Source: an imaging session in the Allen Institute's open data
# A motor cortex neuron that changed its timing more than its strength

For just over two minutes, one cell in a mouse's motor cortex kept an odd schedule. Its activity pulled a water spout towards the mouth, and a sound announced each chance to do so. On twelve trials in a row the cell stayed nearly silent after the sound and typically became active only three seconds later. The wait cost time and gained nothing. Then, from one trial to the next, the cell began starting at the sound or before it. Its activity reached about the same height on both schedules.

The cell produced episodes of activity a few seconds long, as it had before the task began. It also came on when the mouse started licking unprompted, so its episodes may belong to a movement. A second cell trailed it by about a second, and episodes ended promptly after water. In the last minutes they became shorter and no longer clustered in the trials, and performance collapsed. These observations come from twenty cells in one mouse on one day.

## The system and the experiment

Layer 2/3 of motor cortex is a recurrent network that combines sensory and frontal input and passes it to the deeper layers that influence movement. A brain–computer interface gives one of its neurons a known consequence, so we can ask how the network brings that "conditioned cell" into action. In published work on this task, mice learned within minutes. The conditioned cell's response roughly doubled over 40 trials while most surrounding cells changed little, and brief bursts delivered most of the spout's travel in the last second before reward (Daie et al., 2026, bioRxiv preprint, PMC12991118).

Here the mouse was a four-month-old female, six days into water restriction and so presumably early in training. A two-photon microscope followed twenty hand-picked cells 150 µm deep in primary motor cortex, 58 times a second, through a short rest and 13.5 minutes of task. Brightness, which includes some background light, serves as an indirect measure of firing. The records name neither the indicator nor the cell type. The listed genotype carries Cas9 but no calcium indicator, so the cells cannot be assumed to be excitatory, and no gene edit is recorded.

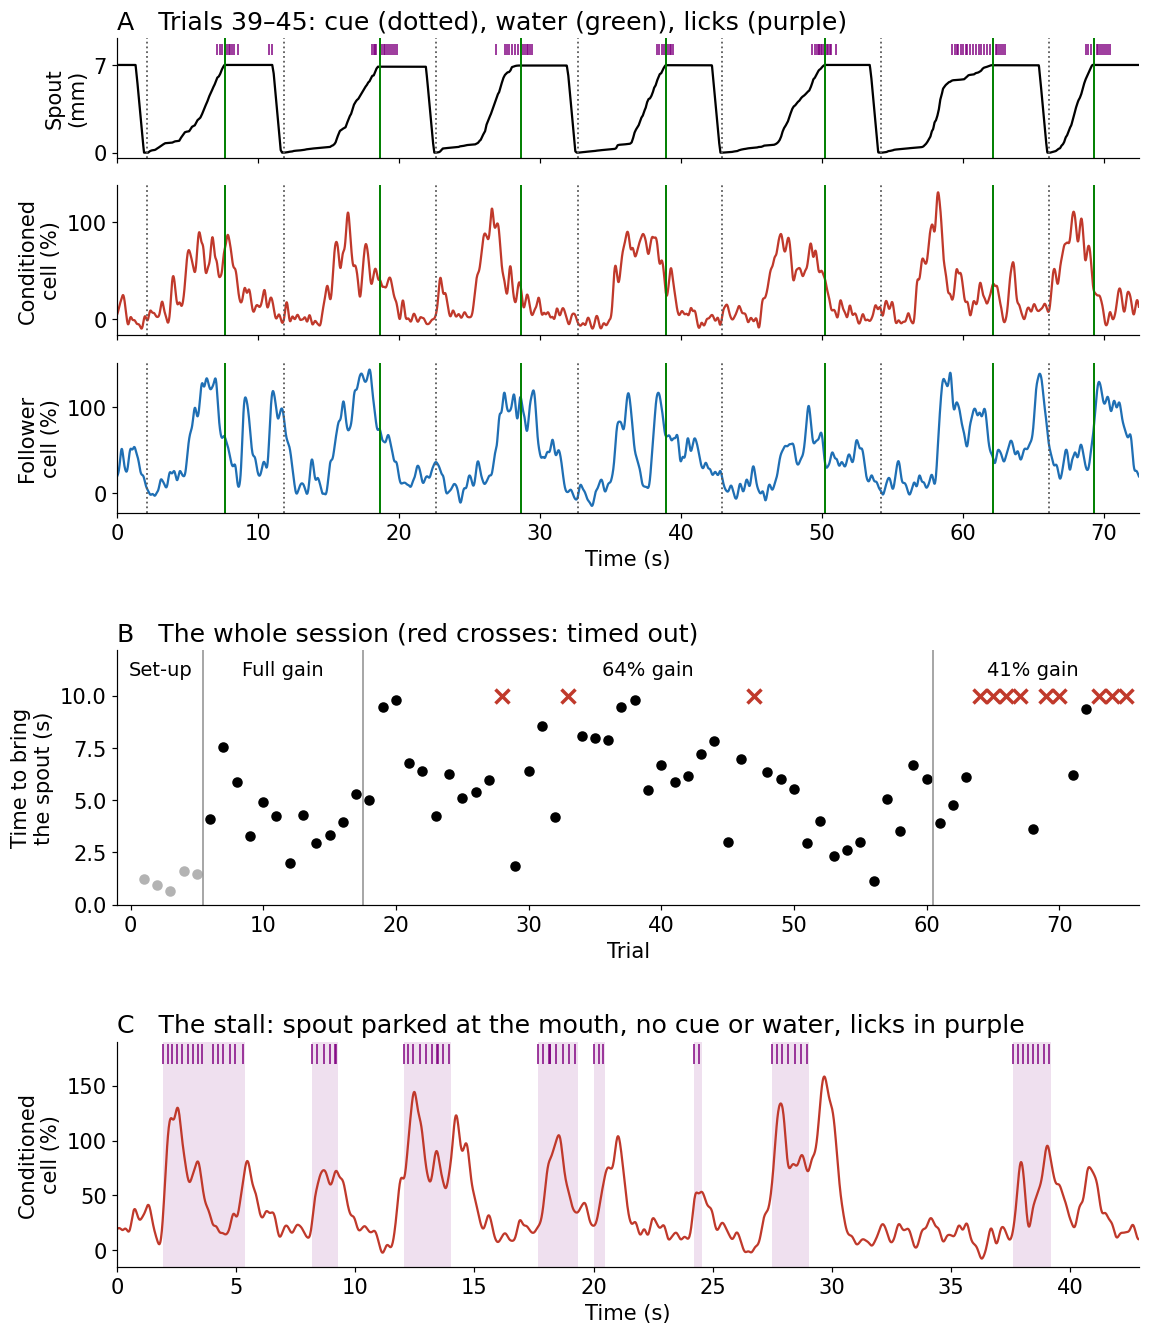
After each sound cue, the spout advanced whenever the conditioned cell was more than 27% brighter than its quiet baseline, and faster the brighter it was. The cell had ten seconds to move it 7 mm, after which a lick released water. Lags in the rig delayed arrival by a median of 0.7 s. About three seconds after water, once the cell was quiet, the spout withdrew and the next cue followed. Five set-up trials are left out of the trial comparisons below. The gain, meaning spout speed for a given brightness, was then lowered twice: to 64% of its starting value at trial 18 and to 41% at trial 61. The spout arrived on 12 of 12, 40 of 43 and 6 of 15 trials at the three settings.

## 1. The conditioned cell already had much of the activity the task required

The cell was busy. It spent 49% of the session above the level that moved the spout, largely in 123 episodes lasting more than a second. The median episode lasted 2.5 s and peaked 80% above baseline. The spout therefore crept in over several seconds, covering only a quarter of its path in the last second before water, unlike the late dash in the published experiments.

At rest, before the task, the cell was above the same level 38% of the time. While above it, the cell averaged 55% over baseline, against 57% for episodes in the task. Only 47 s of the rest recording is usable, so this comparison is rough.

A high success rate thus says little about skill. At the middle gain the spout arrived on 93% of real trials. Mock trials, in which the same rule is applied to the cell's task activity from random starting moments, succeed 90% of the time. Even the resting activity would have succeeded in roughly 60% of ten-second windows. The likely explanation is that the interface tapped a pattern this circuit already produced often, leaving little pressure to build a new one.

## 2. The cell came on when the mouse began to lick

An accident of set-up hints at what that pattern was. Early on, the task stalled for 44 s with the spout parked at the mouth, giving no cue and no water (panel C above). The mouse licked in eight bouts, and the conditioned cell brightened at the start of every one. For the seven that followed a pause of a second or more, it jumped from 18% to 87% above baseline within about half a second. No other cell rose by even a third as much. It later rose with all four dry bouts of five or more licks at the parked spout, though seldom with briefer ones. Brain movement is an unlikely cause, because during trials the tongue's first touch dimmed this cell.

The cell was not a simple tongue signal. It often stayed active after a dry bout, yet faded while the mouse was still drinking. My guess is that it takes part in starting a reach for the spout, or in a facial or postural movement that goes with one. Licks registered only on contact and no video was available, so the mouse may have driven the distant spout with such a movement unobserved.

## 3. The cell held one schedule for minutes, then switched

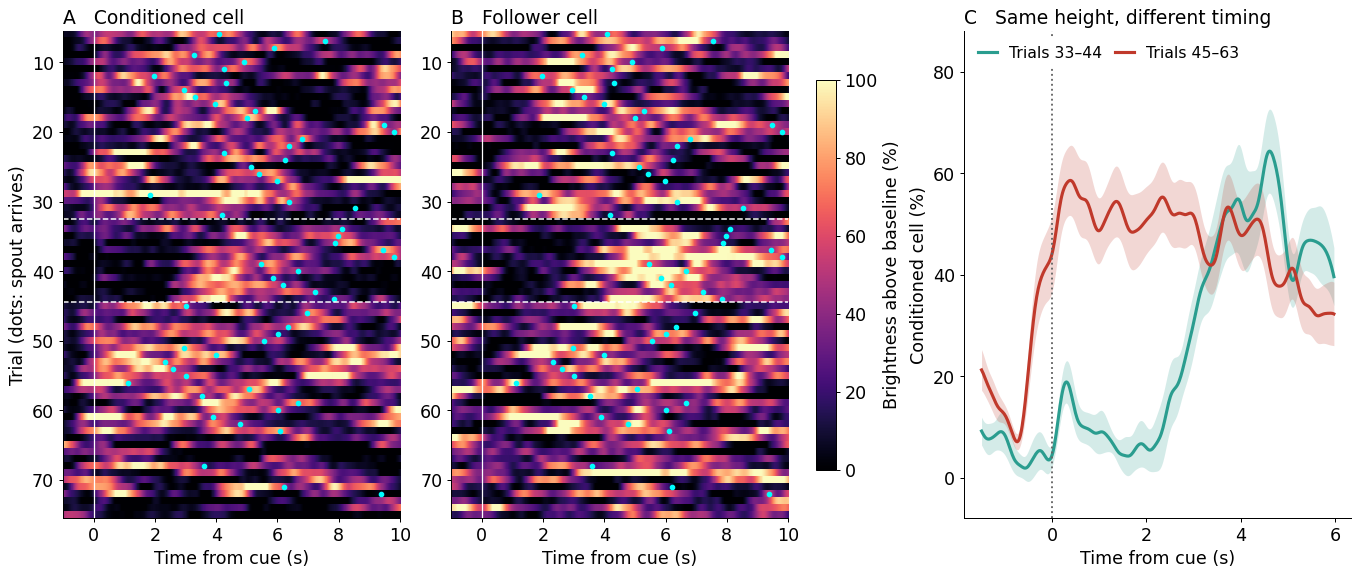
Up to trial 32 the cell mixed its timing, starting within half a second of the cue on 13 of 27 trials and later than 2 s on ten. On trials 33 to 44, sustained activity began a median of 3.1 s after the cue, and later than 2 s on eleven of the twelve. On trials 45 to 63 it was under way within half a second on 16 of 19. During the first two seconds after the cue, the cell averaged 9% above baseline on the late schedule and 52% on the early one. Yet between 3.5 and 5.5 s on the late schedule, it also averaged 52%. Episodes on the late schedule peaked nearly as high (80% against 90%), although they were shorter (2.3 against 3.5 s).

These stretches were picked out after the fact, but the late one is hard to attribute to chance. A run of any length with so unusually quiet a start appeared in about 6 of 1,000 random reorderings of the trials. The gain did not change at either end of it. The imaging field shifted slightly just before it began, but optical dimming would not lift three seconds into every trial.

It is tempting to call the switch learning. At constant gain, the median time to bring the spout fell from 7.9 s on trials 33 to 44 to 4.5 s on trials 45 to 60. But it had been 6.2 s on trials 18 to 32, so the cell got worse before it got better. The overall trend towards faster trials at this gain is no stronger than slow wandering could produce (rank correlation −0.36, p = 0.19). The cell's in-trial brightness did rise 14% from trials 18–44 to trials 45–60, the largest rise in the field, though one other cell matched it.

My guess is that the mouse alternated between two routines, waiting and then acting, or acting straight away, and that the cell took part in the action in both. An abrupt switch between two timings it had already used suggests a change in the input that launches the episode more than a gradual strengthening of synapses onto this cell.

## 4. The cue gave a brief push that did not set the schedule

The conditioned cell did respond at the cue. It rose from 23% above baseline just beforehand to 41% between 0.15 and 0.45 s afterwards, increasing on 46 of the 56 trials that followed a reward. Ordinary recovery from a similarly quiet moment would have reached about 24%. Only two other cells changed reliably at the cue, one brightening by 4% and one dimming by 5%.

The push was about equally large on both schedules. On the late one, the cell went from 4% to 20% and then sank back to 7%. On the early one, it went from 41% to 59% and stayed high. The schedules had thus already diverged before the sound, during the three quarters of a second in which the spout was withdrawing.

This suggests two separable influences: a short sensory or alerting input that arrives regardless, and a slower state that decides whether activity is sustained. The spout stops just before the sound, so either could supply the short input. On the early schedule, the spout's withdrawal may have become the effective signal to begin.

## 5. A second cell followed about a second behind

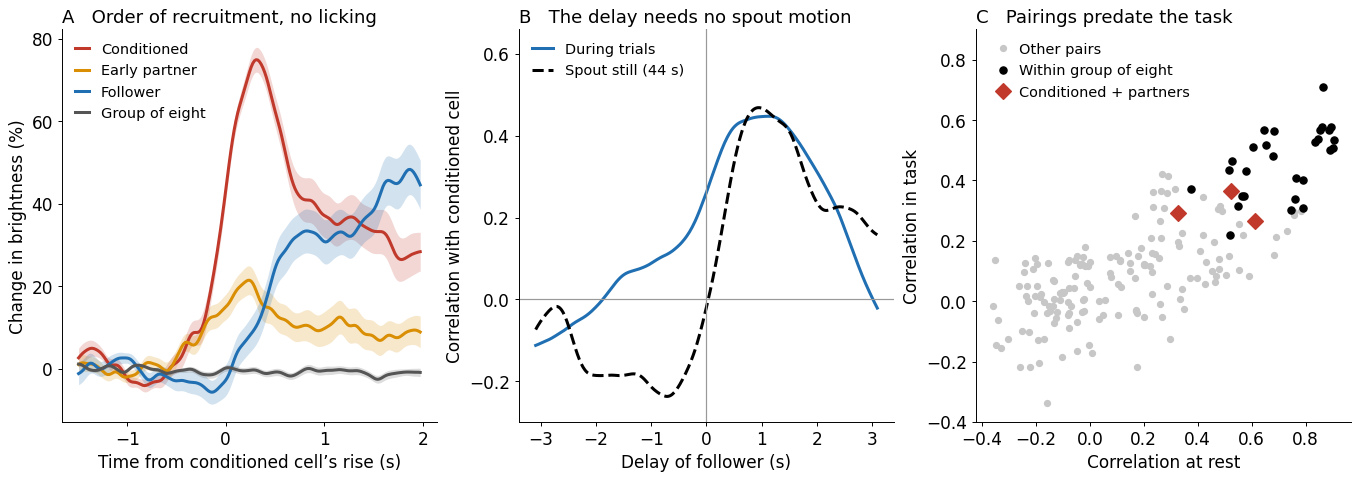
Three cells rose with the conditioned cell. Two did so almost simultaneously: on average an early partner led it by 0.14 s and a second partner trailed it by 0.09 s, each with a correlation near 0.3. The third, the follower, had swings as large as the conditioned cell's, and it matched that cell best at a delay of 1.1 s (95% interval 0.6 to 1.3 s). The correlation at that delay was 0.42, whereas shifting the two records far apart in time never gave more than 0.13. The follower lagged in all sixteen equal segments of the session.

The follower also changed schedule. It reached half its peak 4.0 s after the cue on late-schedule trials and 1.6 s after the cue on early ones. The postponement therefore involved more than the one cell that earned the water.

An obvious explanation is that the conditioned cell moves the spout and the follower senses the motion. The stall argues against this. With the spout motionless, the follower still trailed by 0.9 s, with a correlation of 0.47. The delay also survived away from licking, at 0.8 s. On held-out stretches, the conditioned cell's recent activity predicted 25% of the follower's variance, and adding spout motion and licks raised that only to 26%.

A sluggish indicator in the follower is also an unlikely cause, because the two cells fluctuated on similar timescales, 0.9 and 1.0 s. After abrupt rises of the conditioned cell, the follower stayed flat at first and reached half height 0.5 s later.

A delay of this length is far too long for a single synapse. More probably the cells belong to successive phases of one action or one internally generated sequence. Two further cells dimmed by a few percent when the conditioned cell rose. They may be inhibited during that sequence, although small tissue movements could produce the same dip.

## 6. The circuit's pairings were there before the task

Pairs of cells that fluctuated together at rest also did so in the task. Across all 190 pairs, the two patterns correlated at 0.77, against a chance limit of about 0.22. The conditioned cell's three partners were already among its four closest at rest, with simultaneous correlations of roughly 0.3 to 0.6. Not every link lasted: the fourth fell from 0.59 at rest to 0.08 in the task.

The strongest shared signal in the field did not involve the conditioned cell at all. Eight cells rose and fell together, typically by about 5%, with an average pairwise correlation of 0.72 at rest and 0.46 in each half of the task. From moment to moment this group of eight was unrelated to the conditioned cell (correlation −0.05). It predicted about 1% of that cell's variance on held-out stretches, whereas the three partners and two dimming cells together predicted 30%. The conditioned cell's episodes were therefore selective events, with no field-wide surge behind them.

The group accounts for part of the resemblance between rest and task, which drops to 0.49 among the other twelve cells. It might be a set of steadily firing neurons, perhaps interneurons, that share an input related to the animal's state. It might equally be background fluorescence or changing blood volume, which can alter even an activity-independent fluorescent protein by amounts comparable to real signals (Yogesh et al., 2025, eLife, PMC12119086).

## 7. Activity ended within a second of water

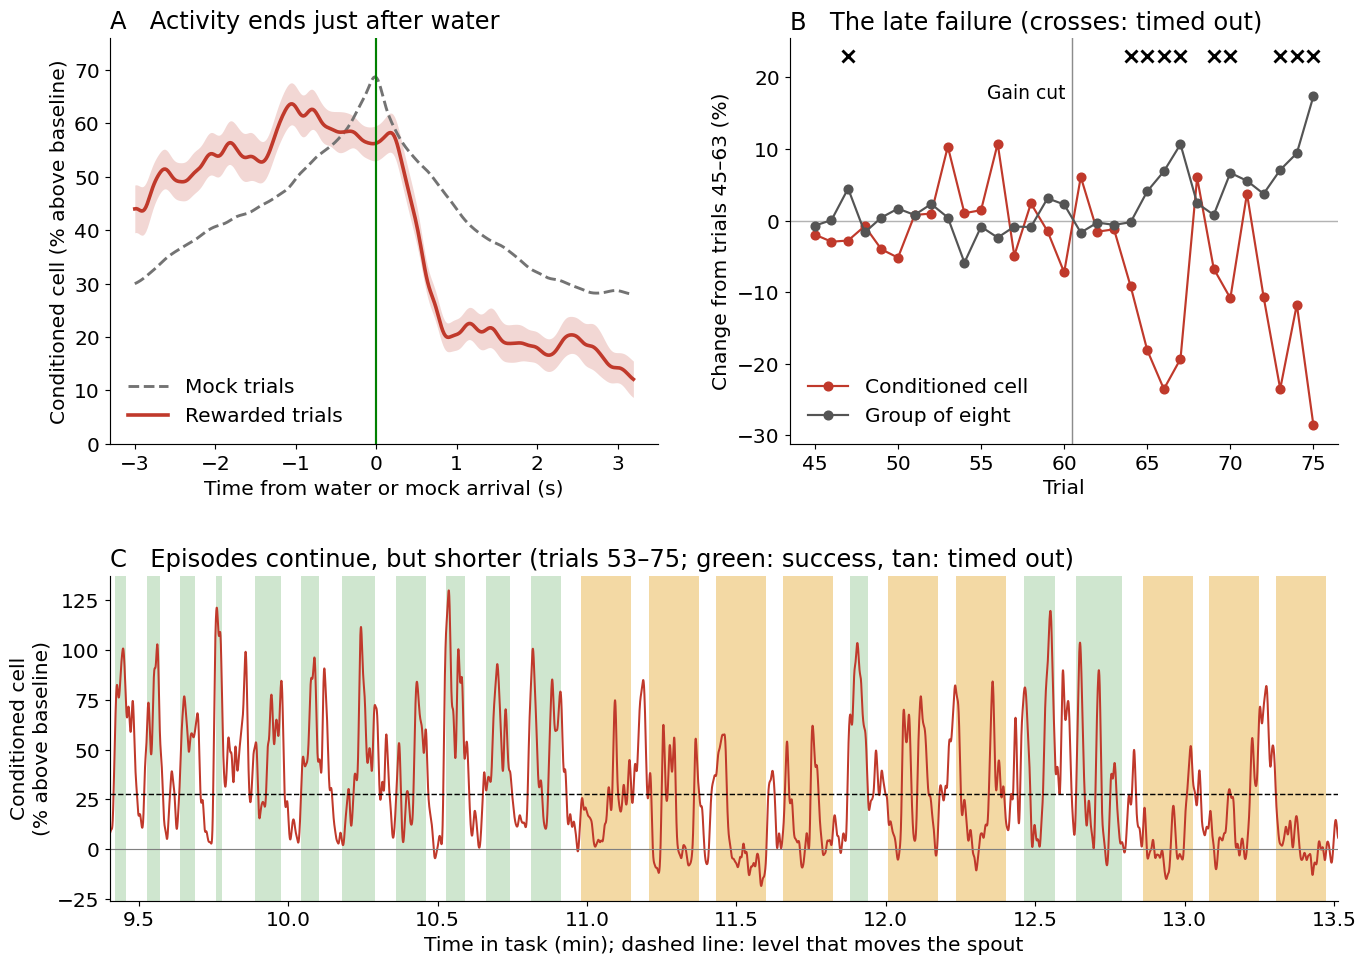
The conditioned cell was 57% above baseline in the second before water. That reveals nothing by itself, because the spout arrives only when the cell is active, and mock trials give 56%. After water, activity held for about a quarter of a second, was halfway down at 0.53 s, and had nearly finished falling by 0.8 s. From one to three seconds after water it averaged 18%, whereas mock trials decayed only to 32% (95% range 26 to 39%). The cell fell on 50 of 56 rewarded trials. After the twelve time-outs it averaged 36%.

The fall was timed to water more closely than to licking. The tongue first touched the approaching spout a median of 0.7 s before water, and the cell averaged 51% during those early licks. Nor did the cell wait for licking to finish. It was halfway down no later when the bout ran 0.95 s past water than when it ended at 0.6 s.

Licking did move the brain. Sideways shifts of 2 to 4 µm in one direction appeared in 45% of measurements during lick bouts and 2% outside them. At a trial's first lick, nine cells abruptly dimmed and two brightened, by up to 15%, and these steps should not be read as tongue signals. The conditioned cell was among those that dimmed. Recovery from the displacement should therefore have brightened it after drinking, the opposite of what happened.

The simplest reading is that getting water ends whatever effort drives the cell. Active inhibition by a reward signal is possible but not required, and about half of all episodes ended without any water.

## 8. In the final failure, episodes shortened and stopped clustering in trials

After the second cut in gain, the cell succeeded three times running and then timed out on nine of the last twelve trials. The harder rule explains only part of this, since at the previous gain at most three of the nine would have succeeded. Episodes kept coming, about nine a minute against ten on trials 45 to 63, but their median length fell from 3.5 to 1.9 s. The cell had been above the spout-moving level for 79% of trial time and 43% of the time between trials. Now the figures were 31% and 49%. Overall it spent about as much time active as at rest.

The field as a whole had not faded. While the conditioned cell's total brightness fell 13%, every member of the group of eight brightened, by 6% on average. From trial 45 onward the two moved in opposition (correlation −0.76). No such opposition held over trials 6 to 63 (0.06), so it is not a fixed property of the circuit.

Optical drift may have contributed. The image's match to its reference, away from licking, worsened by about 12% over the session. The cell's level between episodes also sank by about 9%, through either less firing or dimming, and restoring it would have rescued three of the nine failures. Steady dimming cannot be the whole story, because on the three late successes the cell peaked as high as before. The mouse drank on all three, with 4 to 14 licks against a typical six, giving no clear sign of satiety.

My guess is that the mouse slipped in and out of engagement once water became harder to earn. In a quieter state the input that drives episodes would be less sustained, and the group of eight would brighten, through either its firing or a change in blood flow. Each failure would then remove a reason to try again.

## What this adds

Published work finds that learning this task enlarges the conditioned cell's activity late in the trial, and attributes it to local connections that reroute preparatory activity (Daie et al., 2026). This session neither confirms nor contradicts that mechanism. It shows a different way for performance to vary when the chosen cell is already very active. The cell had its episodes and its partners before the task began. Slow trials, fast trials and failure then went mainly with when those episodes started and how long they lasted. Their link to unprompted licking suggests that the mouse may have worked the interface with a movement it already knew.

